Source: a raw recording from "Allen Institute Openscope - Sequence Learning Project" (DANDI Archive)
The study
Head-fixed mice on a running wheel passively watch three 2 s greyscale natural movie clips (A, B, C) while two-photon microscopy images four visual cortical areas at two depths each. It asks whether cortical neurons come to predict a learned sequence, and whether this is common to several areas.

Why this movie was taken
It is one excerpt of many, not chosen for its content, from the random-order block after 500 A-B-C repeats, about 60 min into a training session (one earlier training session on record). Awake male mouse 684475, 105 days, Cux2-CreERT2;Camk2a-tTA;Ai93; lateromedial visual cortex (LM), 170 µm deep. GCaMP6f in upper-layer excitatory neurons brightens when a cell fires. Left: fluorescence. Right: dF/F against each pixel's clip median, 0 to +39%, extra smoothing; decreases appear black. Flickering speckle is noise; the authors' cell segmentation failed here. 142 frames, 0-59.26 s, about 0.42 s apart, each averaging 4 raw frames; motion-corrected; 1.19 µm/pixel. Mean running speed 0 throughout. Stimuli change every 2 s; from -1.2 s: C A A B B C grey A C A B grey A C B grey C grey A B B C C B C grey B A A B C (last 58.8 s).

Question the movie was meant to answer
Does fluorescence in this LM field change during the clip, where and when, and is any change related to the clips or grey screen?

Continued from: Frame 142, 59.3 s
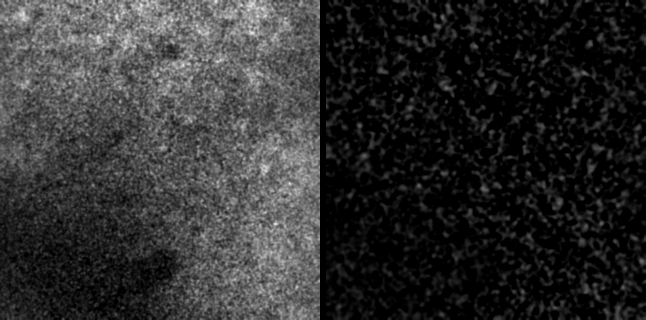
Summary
LM's upper-layer excitatory neurons fire sparsely: small groups burst, GCaMP6f brightens, and the signal fades within one or a few frames while others take over. The mouse sat still throughout. The same cells return in the same places at the same phase of a clip. In A, one soma far from the dark region fired about 1-1.5 s into all eight presentations (for example 1.7, 3.8, 13.9, 18.1, 24.0, 35.7, 53.8 and 55.9 s), and one near the margin in seven. B recruited a chain: a pair beside the dark region at 0.1-0.7 s (each in eight of nine B clips), a soma deeper in the bright tissue at 0.5-0.9 s, then a soma beside the small vessel at about 1.4 s and its neighbour toward the dark region just after, both in all nine. C drove few cells, but one inside the dark region fired late in seven of eight C clips. Grey was usually quiet, yet one soma fired in three of five grey periods (21.4, 33.6, 49.6 s). The learned A-B-C order was not needed for the A or B responses.

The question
Fluorescence clearly changes, in isolated somata and a few probable dendrites scattered through the field, and much of it follows the clips. The A and B cells keep their phase whatever precedes the clip (C, A, grey or B for A; A, B, C or grey for B), far more consistently than shuffled clip labels would give. This fits brief, well-timed episodes of firing to natural movies, as described in V1 (PMC8397750). In a recording of this mouse three days later, apparently of the same tissue, the two matching A positions fired in mid-A in all five A clips. A corner soma is less selective, firing in A and C. Diffuse fluorescence also rises by about 1% in the middle of B. That could be neuropil, but it appears in the dark region too, so stray screen light is not excluded. The tissue moved sideways by less than 1 µm, so lateral motion does not explain the firing; small focus changes could still alter brightness. Response strength varies, so weak effects of sequence cannot be excluded.

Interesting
1. Late B ends with a hand-off between two cells about 60 µm apart: the vessel-side soma leads and the neighbour peaks with it or up to one frame later, in nearly every B clip. They could prefer successive scenes, or local connections could help order them. The order is well supported, its cause unknown. Playing B reversed or as isolated scenes would separate scene tuning from ordered recruitment; silencing the leader optically would test connections.

2. One soma fires 0.6-0.8 s into grey, after B once and after C twice, but not in two other grey periods and in no clip. This could be an offset response, expectation of a clip, or spontaneous spiking; time-specific firing in grey gaps has been reported in V1 of sequence-trained mice (PMC10849505). That it is one cell is very likely, the cause is not known. Many grey periods of varied length, before and after learning, would distinguish these.

3. A soma just across the vessel joins late B strongly at 38.2 and 52.1 s and weakly at 28.2 s, but not clearly in the other six B clips, although the vessel-side soma fires in all. Preceding clip does not explain it: it fired after A once and failed after A three times. Trial variability, brain state or slight focus changes could. Many B repeats with pupil size and a calcium-independent focus reference would test this.

